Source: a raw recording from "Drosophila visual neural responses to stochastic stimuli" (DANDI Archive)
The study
The authors image neurons of the motion-detection circuit in the optic lobe of living fruit flies during visual stimulation. They alter ion channel expression in single cell types to ask how the timing of excitatory and inhibitory inputs sets the speed tuning of motion detection. Mi1 is one of the excitatory medulla inputs to the direction-selective T4 cells.

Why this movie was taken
It is one of many recordings, collected to measure the visual response dynamics of identified cell types in control and manipulated flies. This female overexpresses the potassium channel slowpoke in Mi1; other recordings use NaChBac or no manipulation. Two-photon imaging (930 nm) of Mi1 axons with GCaMP6f, brighter as calcium rises. One grey panel, scale not recorded. The clip, 0 to 59.69 s, is an excerpt from late in the session; each of 195 frames averages 4 raw frames (about 0.31 s at the stated 13 Hz; the series header says 3 Hz, taken as an error), so faster changes are blurred. Light smoothing, fixed contrast; frames appear already motion-corrected, so jumps or black margins can be artefacts. Bleaching is uncorrected. Stimulus content and times are not stored; horizontal stripes or uniform flicker are probably stray stimulus light.

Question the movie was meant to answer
Does the calcium signal in Mi1 axons change over time in this fly during the visual stimulus session, and if so where, when and how uniformly across the field?

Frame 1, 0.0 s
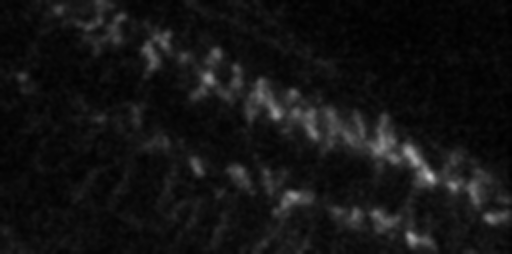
Mi1 neurons repeat once per visual column, so each carries the contrast signal from one point in the fly's view. In other work, L1 is inhibitory onto Mi1 and quiets when light increases; Mi1 then depolarises, and its axon terminals in medulla layers M9-10 excite T4 dendrites with acetylcholine. T4 compares this input with differently timed excitation and inhibition from neighbouring columns, so the time course of Mi1 helps set its preferred speed. Here Mi1 carries extra slowpoke, a potassium channel opened by calcium and depolarisation, which should hasten repolarisation and probably shortens or shrinks calcium responses. The recording probes how GCaMP6f calcium signals in these axons evolve during visual stimulation.

At this moment the Mi1 arbors show low to moderate GCaMP6f signal, strung along two roughly parallel layers as separate clumps, as expected of columnar cells. The denser layer is probably the M9-10 terminals and the sparser one the M5 arbors, with faint neurites running beyond it, probably toward the outer medulla. Some arbors, especially toward one end of the denser layer, are brighter than others, but differences in expression or focal plane could explain that as well as calcium. One frame cannot distinguish resting calcium from an ongoing response.

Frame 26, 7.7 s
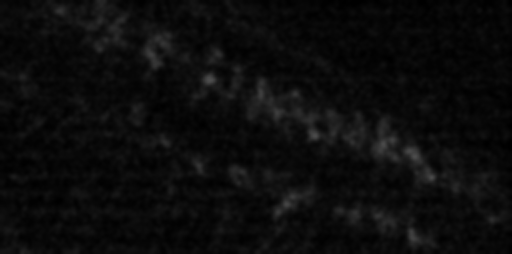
Mi1 calcium falls together across many columns, ending a high-calcium state that was itself pulsing. GCaMP6f signal peaks near 1.2, 2.5 and 3.7 s and sags by roughly 40% between peaks in both layers. From 3.7 s it drops steeply, reaching about a quarter to 40% of that peak by 5.2 s, and then stays almost flat to 7.7 s. The opening frame, which I called low to moderate, was therefore well above this cell population's low state.

Such a shared fall suggests a wide-field stimulus change rather than a small moving feature, but not a darker screen: stray stimulus light beside the tissue keeps the same average throughout. Its rhythm changes instead. In the high state it varies from frame to frame; from 4.0 s it is steady between frames but striped within them, as flicker far faster than the frame rate would be. Mi1 probably follows slower brightenings, each lifting L1 inhibition and opening calcium channels, and averages the fast flicker away. Bleaching would not act this abruptly, and the arbors keep their shape and place, arguging against a large focus shift. Whether slowpoke sharpens this frequency limit needs a control.

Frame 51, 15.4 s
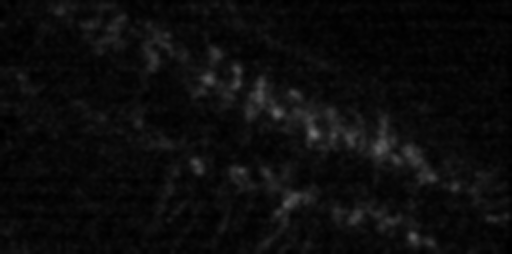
Mi1 cells go through a second shared calcium cycle, so the earlier fall was part of repeated activity, not a one-way loss. GCaMP6f signal is still low in most arbors at 8.9 s, jumps in both layers by 9.5 s, is highest near 12.3 to 12.6 s, then falls mostly between 13.8 and 14.5 s. This recovery rules out bleaching as the main cause. At the high point, thin neurites join terminals to arbors in the sparser layer, supporting my reading of both layers as parts of the same columnar cells.

The columns are not identical. One terminal brightens locally at 8.9 s, ahead of most neighbours, and the outermost columns beyond the brighter end also start then. Columns at that end fall close to their floor by 15.4 s, while mid-layer terminals stay about one and a half times theirs. Each column probably sees a different contrast sequence on top of a shared drive, though expression and cell-to-cell differences could contribute.

Stripes vanish at 8.9 s and return at 14.2 s, so the striped low state and the high state each last about five seconds at nearly the same average light. This supports slow flicker driving Mi1 and fast flicker leaving it quiet.

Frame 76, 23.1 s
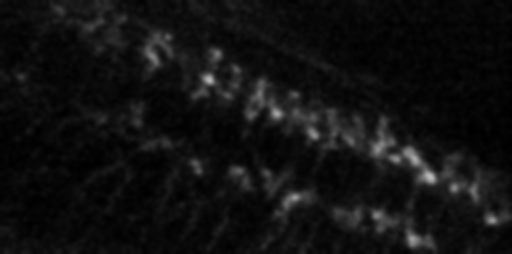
Mi1 cells enter a third shared high-calcium state, but this time the columns do not start together. GCaMP6f signal keeps falling to a low near 17.8 s. By 19.1 s terminals at one end of the denser layer, the end that faded most in the last cycle and also rose slightly early at 8.9 s, are recovering while mid-layer terminals stay dim. The rest join between 20.0 and 20.9 s. Calcium then pulses, dipping in both layers near 21.5 s and recovering from 21.8 s, and is still high at 23.1 s.

GCaMP6f responds within a fraction of a second, so a lag of one to two seconds between columns probably reflects their input. The same columns leading twice suggests a lasting difference in what or how well they see, as much as chance local contrast. Slight movement or refocusing may sharpen the later frames but does not order the columns.

Stripes weaken but persist to about 18.5 s, and calcium starts to rise from 19.1 s, once stray light again varies from frame to frame. The end of fast flicker therefore precedes this rise closely, as it did the last one.

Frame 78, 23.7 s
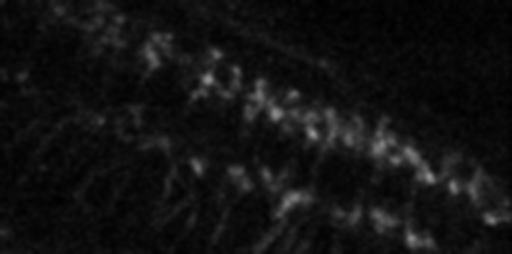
Mi1 cells are still in the third high-calcium state, which is pulsing rather than ebbing. GCaMP6f signal dips in both layers by roughly a fifth at 23.4 s. By 23.7 s mid-layer terminals are back at their 23.1 s level, while the brightest terminals toward the end of the denser layer, and some M5 arbors beneath them, remain somewhat lower. Stray stimulus light is also dim at 23.4 s and back at 23.7 s, so a brief darkening that renewed L1 inhibition is the likely cause.

Dips of this size have punctuated every high state so far, so this one need not mean that a peak has passed. Extra slowpoke could deepen such dips by repolarising the membrane, but this fly alone cannot show that.

The interval is only 0.6 s. Different fine neurites come into view meanwhile, so a slight focus shift could explain part of the difference between columns.

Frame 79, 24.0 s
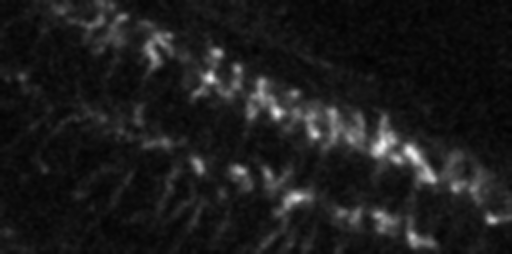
Mi1 cells answer what is probably an abrupt brightening of the screen, and calcium rises in every imaged column at once. Within one 0.3 s frame GCaMP6f signal grows about 1.6- to 2-fold in terminals along the whole denser layer, most at the end that had just dimmed, with M5 arbors gaining almost as much. Stray stimulus light beside the tissue nearly doubles in the same frame, to a level above any earlier one.

A light increment quiets L1, so Mi1 is released from inhibition, depolarises and opens its calcium channels. Because all columns gain together, a wide-field step explains this better than changes in local contrast. Extra slowpoke evidently does not prevent a strong further rise on top of calcium that is already high. The arbors also look sharper, so a small focus gain or less motion blur may add to the increase, but it could not brighten the empty background.

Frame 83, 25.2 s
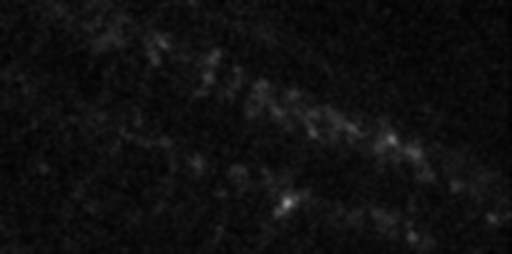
Mi1 cells let their calcium fall while the light stays bright, so the rise at 24.0 s was a transient response to the brightening. GCaMP6f signal is lower in most terminals and M5 arbors by 24.3 s, falls steeply by 24.6 s and is low almost everywhere by 24.9 s, the fine neurites fading into background. Stray stimulus light meanwhile holds its new high level to 25.2 s. A dimming screen is therefore not the cause. In other work, Mi1 calcium also peaks after a light step and decays to a plateau within two seconds (PMC6845231). Recovery of L1 inhibition, inhibition from the surround, or Mi1's own potassium channels, including the extra slowpoke, could all contribute.

Columns that rose at different times at 19 to 21 s fall nearly in step, with a decay time near half a second. That is not far from GCaMP6f's own, so calcium itself may drop faster. Arbors keep their positions, so a focus shift is unlikely to explain most of the loss.

By 25.2 s the decline has levelled off. One M5 arbor stays bright against dim neighbours and gains slightly, perhaps a local response, though slight movement could contribute. No stripes accompany this fall, so fast flicker is not the only condition that leaves Mi1 quiet.

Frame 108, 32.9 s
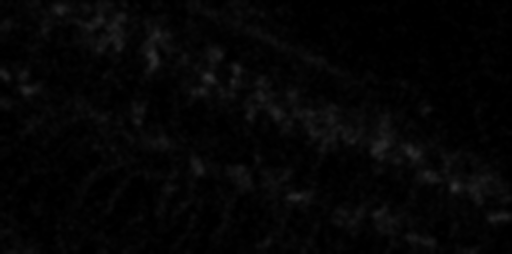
Mi1 cells settle to their lowest calcium as the light goes out, and then stay quiet without the cycling seen so far. Stray stimulus light drops between 25.5 and 26.2 s to well under a tenth of its level, so the screen probably went dark. Over the same moments the GCaMP6f signal of the arbors, measured above that background, falls by a further 40% or so in both layers, and the M5 arbor that stood out fades to near its neighbours by 27.7 s. Nothing more than frame-to-frame flicker follows to 32.9 s. The level at 25.2 s was thus the low end of a response in bright light, not the floor.

Darkness excites L1, and in other work L1 activation hyperpolarises Mi1 and lowers its calcium (PMC6079023). Extra slowpoke would then have little calcium or depolarisation to open it.

Much of the visible darkening is lost stray light rather than calcium. From about 26.5 s the M5 arbor also changes shape, arbors at the sparser layer's dimmer end stand out and a thin fibre sharpens beyond the terminals. The imaged plane probably shifted slightly, though most arbors stay recognisable.

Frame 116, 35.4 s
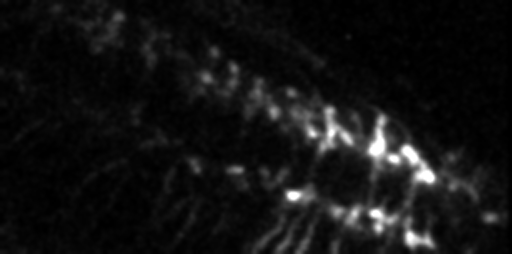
Mi1 cells leave the quiet state column by column, so calcium now rises as a sequence across neighbouring columns. GCaMP6f signal is still low at 33.2 s, then lifts slightly by 33.8 s in terminals at the extreme of the denser layer's brighter end. It strengthens and spreads inward by 34.5 s, then jumps in adjacent columns by 35.1 s. By 35.4 s mid-layer terminals are joining, the first ones are dimming, and the opposite end remains low.

This order suggests a bright edge or bar crossing the fly's view, lifting L1 inhibition from successive Mi1 cells, although separate local flashes could also fit. Terminals, M5 arbors, their links and the outer neurites rise nearly together, so depolarisation probably spreads through each cell, opening calcium channels. Extra slowpoke clearly still permits large responses.

Sharper arbors suggest some refocusing, but the spreading onset and early dimming argue against focus alone.

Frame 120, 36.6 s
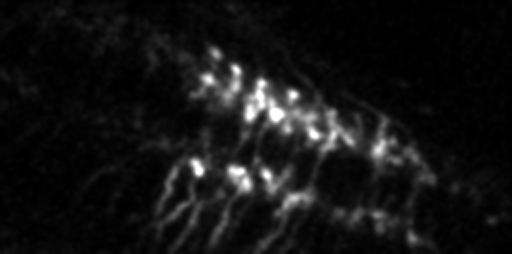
Mi1 cells pass the calcium response on to the next columns, so a band of activity now travels along the medulla while the columns behind it recover. Terminals at the leading end dim from 35.7 s and have lost most of their GCaMP6f signal by 36.6 s. Mid-layer terminals rise slightly at first, then jump at 36.3 s together with the M5 arbors beneath them. The next columns outward follow at 36.6 s, while the far end stays dim.

This strengthens the case for a moving bright edge or bar. As the feature reaches each column, L1 inhibition probably lifts and Mi1 depolarises. The decline could mean a bar has passed, or that Mi1 responds transiently to an edge, as in other work. Extra slowpoke might hasten repolarisation in either case.

Outer neurites and links brighten with their own columns, supporting cell-wide depolarisation. Opposite changes in arbors that hold their places make a simple focus shift unlikely.

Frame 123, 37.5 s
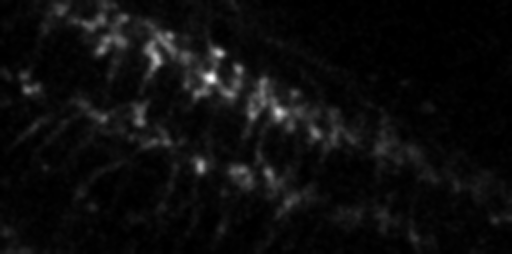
Mi1 cells carry the activity band to the far end of the imaged medulla, while calcium drains from the columns behind it. Terminals just beyond the mid-layer, faint at 36.3 s, brighten by 36.9 s and peak between then and 37.2 s. The next columns join at 37.2 s, and the outermost are still gaining at 37.5 s. Meanwhile mid-layer terminals and their M5 arbors fall steadily from 36.6 s, and the end that led is nearly dark. The far columns were therefore dim because they had not yet been driven, not because they lacked GCaMP6f or could not respond.

The continued order fits a feature crossing the fly's view, lifting L1 inhibition column by column. Each response lasts about one to two seconds at half its height, longest in the columns near the end that led. Slowpoke may contribute to the ending, but indicator decay and the stimulus's own duration would also shape it, so a bar and an edge remain indistinguishable. A few terminals stay brighter than their neighbours, probably through higher expression or slower calcium clearance.

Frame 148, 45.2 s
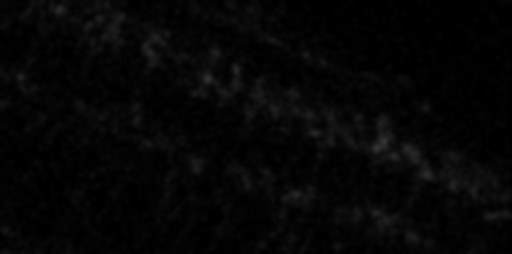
Mi1 cells finish the travelling response and return to a quiet, low-calcium state. The outermost far-end terminals, with their M5 arbors and neurites, peak near 38.2 s at about two and a half times their 37.5 s level, then fade through 38.8 s to baseline by about 39.7 s. The band had therefore not finished there at 37.5 s, and its peak took about 3.4 s to pass from the first columns to the last.

As the far end responds, a small terminal cluster at the end that led brightens again, weakly, from 38.2 s and most near 38.8 s, to about a third of its first response. A second bright feature or local flash probably reached those columns, unless they also see part of the place the first feature has now reached. It does not launch another sweep: by 40.0 s both ends and the columns between are dim, although a very fast one could be missed.

Calcium then stays low to 45.2 s, apart from a slight, flicker-sized gain in some terminals near the leading end. Individual terminals keep their shapes, so this loss is mostly calcium rather than focus. L1 inhibition has probably returned, holding Mi1 calcium channels closed.

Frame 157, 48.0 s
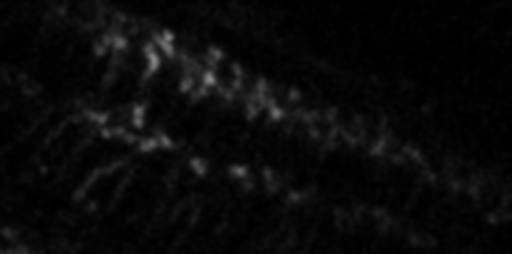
Mi1 cells begin a second travelling response, this time from the end where the first band finished. Far-end terminals rise from 46.5 s and peak between 46.8 and 47.1 s, then fade as the next terminals inward peak at 47.7 s. Those beyond also rise to 47.7 s and sag slightly by 48.0 s. M5 arbors and outer neurites follow their own columns in the same order, supporting cell-wide depolarisation as L1 inhibition probably lifts. Neighbours rising and falling oppositely argue against focus alone.

Two weaker changes accompany this front. Terminals at the opposite extreme rise from 45.8 s and fade after 46.8 s; they also brightened weakly as the first band ended, so they may respond to a feature near the far end's view. A mid-layer group rises at 46.5 s and holds about a fifth of its earlier peak, with no clear movement of its own. One bright feature moving opposite to the first explains the main order, while faint extra light or local flicker could add the rest. Calcium rises less in the far-end terminals than in the first band. Half-height durations near one second leave these responses brief despite, or partly because of, extra slowpoke.

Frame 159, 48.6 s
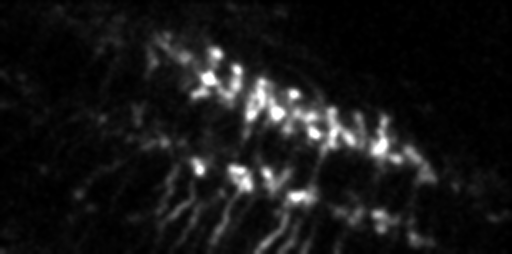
Mi1 cells carry the second front into the central columns, where the calcium rise becomes much stronger and wider. GCaMP6f signal jumps by 48.3 s, most in the columns next to those already active, and less with each step toward the end where the first band began. By 48.6 s the nearer mid-layer terminals and their M5 arbors are highest, and columns on the far side of the block are catching up. Terminals and M5 arbors behind the front fade, while the extreme ahead of it stays dim. Outer neurites and a thin link between the layers brighten with their columns, again supporting cell-wide depolarisation.

The graded onset continues the order seen since 46.8 s, so one feature moving across the fly's view remains the simplest cause. It probably lifts L1 inhibition over many neighbouring columns within a few tenths of a second, either because it is wide or because it brightens or speeds up here. Slight refocusing may sharpen the arbors but cannot easily explain fading and brightening side by side. Extra slowpoke still permits large calcium entry.

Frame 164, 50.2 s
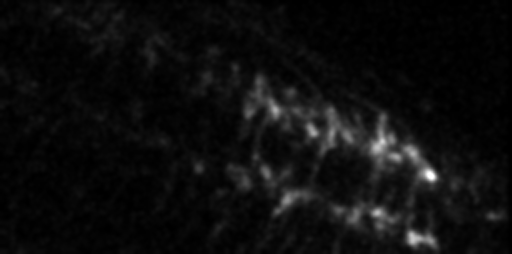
Mi1 cells hand the strong response on to the columns at one end of the imaged medulla while the central block loses its calcium. The side of the block that rose first fades first, by 49.2 s, and mid-layer terminals and their M5 arbors follow steadily to 50.2 s. Columns at the other end meanwhile climb at 49.2 s and peak between 49.5 and 49.8 s in terminals and M5 arbors. By 50.2 s they too are weaker but remain the brightest, and terminals at the extreme beyond them are just beginning to gain.

Rise and decay thus keep the order that began at the far end near 46.8 s, opposite to the first band. This fits a bright feature crossing the fly's view the other way. Behind it, L1 inhibition has probably returned, closing Mi1 calcium channels. Extra slowpoke may speed repolarisation, but the fade lasts about a second, so indicator decay and calcium clearance could contribute. Thin fibres appearing beyond the terminals hint at a slight focus shift, which cannot explain one set of columns rising beside fading neighbours.

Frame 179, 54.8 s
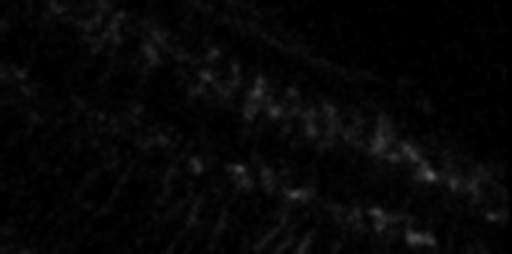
Mi1 cells clear the second travelling response, rest at low calcium for almost three seconds, then begin a weak shared rise. Terminals at the extreme edge reach a small peak at 50.5 s, the last step of the sweep, which has taken about 3.7 s from the far end's first peak, close to the first band's 3.4 s. GCaMP6f signal in the columns still active at 50.2 s collapses by 51.1 s in terminals, M5 arbors and links alike. From 51.7 to 54.5 s all columns are at their floor, probably because L1 inhibition again keeps Mi1 calcium channels closed.

By 54.8 s calcium rises modestly in mid-layer columns and more in those that faded last, in both layers, while the opposite end changes little. With no clear column-to-column order, one input probably relieves L1 inhibition across many columns at nearly the same time. However, outer neurites sharpen while links between the layers stay faint, so a focus shift may contribute. The weaker rise cannot be pinned on slowpoke, since stimulus strength is unknown.

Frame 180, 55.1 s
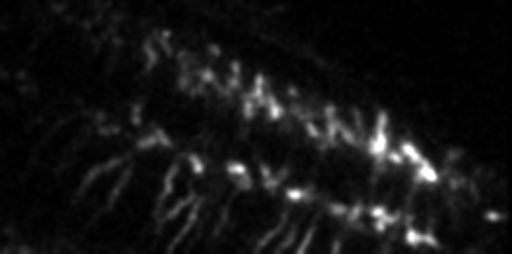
Mi1 cells turn the weak rise into a strong calcium response across most of the imaged columns within one 0.3 s frame, so what I called a weak rise at 54.8 s was only its onset. GCaMP6f signal climbs most in terminals of the columns that faded last after the previous sweep, some now reaching the display ceiling, and clearly in mid-layer terminals. M5 arbors and outer neurites rise too, and faint links now join the layers in the strongest columns, supporting cell-wide depolarisation. Terminals at the opposite extreme barely change.

A bright feature probably lifts L1 inhibition over many columns at once, opening Mi1 calcium channels. A flash of the whole screen is unlikely, because stray stimulus light stays near its dark level, unlike at the step near 24.0 s. A narrow bar or edge lying almost parallel to this row of columns would reach them nearly together; a fast sweep along the row would be hidden by frame averaging. Extra slowpoke clearly does not prevent this steep entry. Arbors and neurites also sharpen while a thin fibre beyond the terminals fades, so a slight plane shift or less motion blur probably exaggerates the jump.

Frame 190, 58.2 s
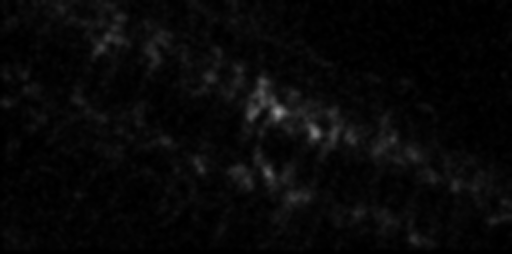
Mi1 cells extend the calcium rise to every imaged column, then clear it from both ends toward the middle. By 55.7 s the extreme that barely changed at 55.1 s overtakes the rest, its terminals reaching the display ceiling as M5 arbors, links and outer neurites brighten too. Those columns were therefore late, not unresponsive. They stay high at 56.0 s and are fading by 56.6 s, as are the columns that led at the other end. Mid-layer terminals and their M5 arbors respond twice: they pause or sag slightly at 55.7 to 56.0 s, then climb to their highest level at 56.6 s. By 57.2 s both ends are much lower, and by 58.2 s only a weak central remnant persists.

Stray stimulus light stays low while calcium peaks, so a whole-screen flash is unlikely. A bar lying along this row of columns and moving across it could reach all of them within a fraction of a second and leave the middle last. Two features meeting at the centre would give a similar order. L1 inhibition probably returns at the ends first, closing Mi1 calcium channels. Arbors largely keep their places, arguing against focus as the main cause. Mid-layer columns fade over a second or more, so extra slowpoke does not make every calcium response end abruptly.

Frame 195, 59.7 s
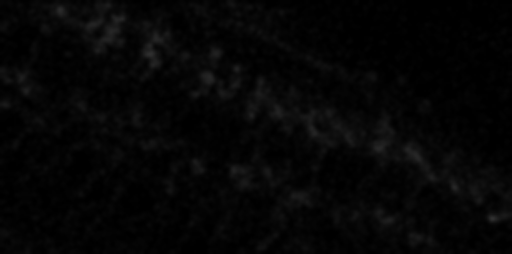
Mi1 cells clear the last calcium from the central columns, leaving the whole imaged strip quiet as the clip ends. GCaMP6f signal in the mid-layer terminals, their M5 arbors and the link between them falls steadily from 58.2 s and is level with neighbouring columns by 59.4 s. Two compact terminals stay brightest longest, probably through higher expression or slower local clearance. Columns at both ends, already low, change little.

From the peak near 56.6 s the decline takes almost three seconds to complete, partly because it starts high. Its decay time, about 0.9 s, is roughly twice the 0.5 s of the fall from 24.0 s in the same cells. GCaMP6f's own decay therefore cannot alone set this slower pace. L1 inhibition may be returning gradually here, or a larger calcium load may take longer to pump out, and extra slowpoke evidently does not enforce a fixed fast ending.

Slight gains in a few end terminals by 59.7 s are flicker-sized, and a thin fibre sharpening beyond the terminals hints at a small plane shift, so no new response is evident.

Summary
Mi1 cells repeat once per visual column and carry local brightness to T4. In other work, light relieves L1 inhibition, so Mi1 depolarises and calcium enters its arbors. Until 24 s the imaged columns cycled largely together: high and pulsing to 3.7 s, low from about 5 to 9 s, high to 13.8 s, low near 17.8 s, and high again from about 21 s. At 24.0 s stray light nearly doubled and calcium rose in every column, then collapsed by 24.9 s while the light stayed bright. The screen probably went dark by 26.2 s, and calcium sat at its floor until about 33 s. A band of calcium then crossed the columns, peaking from 34.8 to 38.2 s, with terminals, M5 arbors and neurites of each column rising nearly together. A second crossed in the opposite direction, from 46.8 to 50.5 s, strongest in the central and later columns. A third response reached all columns between 54.8 and 55.7 s, lingered centrally, and was gone by 59.7 s. Extra slowpoke did not prevent strong, repeated calcium entry.

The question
The movie clearly shows that Mi1 calcium changes repeatedly, in both arbor layers and the fine neurites. Uniformity varies: changes were broadly shared before 25 s, though columns began the third rise up to two seconds apart. Later changes were sequential: mid-layer columns were active between dim ends at 36.6 s, and the central and one end's columns at 50.2 s. Neighbours rising while others fell in place cannot be explained by focus or bleaching alone. Stray light ties calcium to flicker rhythm, a bright step and darkness, but stimulus content is not stored. Slowpoke's effect cannot be judged from single flies, and small plane shifts, display saturation and frame averaging limit amplitudes and speeds. Decay times ranged from about 0.5 s after 24.0 s to 0.9 s after 56.6 s, so no single clearance rate ended every response.

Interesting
1. High and low calcium alternated about every five seconds at nearly equal average light, low when stray light was striped by fast flicker. Another slowpoke fly showed the same opposition. Mi1 probably follows slow but not very fast brightness changes. Confidence is good for the association, moderate for the cause. Test with flicker of stepped frequency at fixed mean light in slowpoke and control flies.

2. After the bright step, calcium fell within 0.9 s to about a tenth of its peak above the dark floor, with the light still on. In one NaChBac recording a similar step left about 40%. Ion channels in Mi1 may set how long light is reported, but in other work unmanipulated Mi1 also decays to a plateau within two seconds (PMC6845231). Confidence is high for the fall, low for the channel effect. Test with identical steps in several flies of each genotype, with voltage imaging.

3. Activity crossed the columns in opposite orders at similar speeds, about 3.4 and 3.7 s, then reached them nearly together. Bars or edges moving both ways along the row and then across it could give this, and the NaChBac recording shows sweeps of both orders too. Mi1 thus reports successive positions, with direction left for T4 to extract. Confidence is good for the order, moderate for the stimulus. Test with bars of known direction after mapping each column's receptive field.

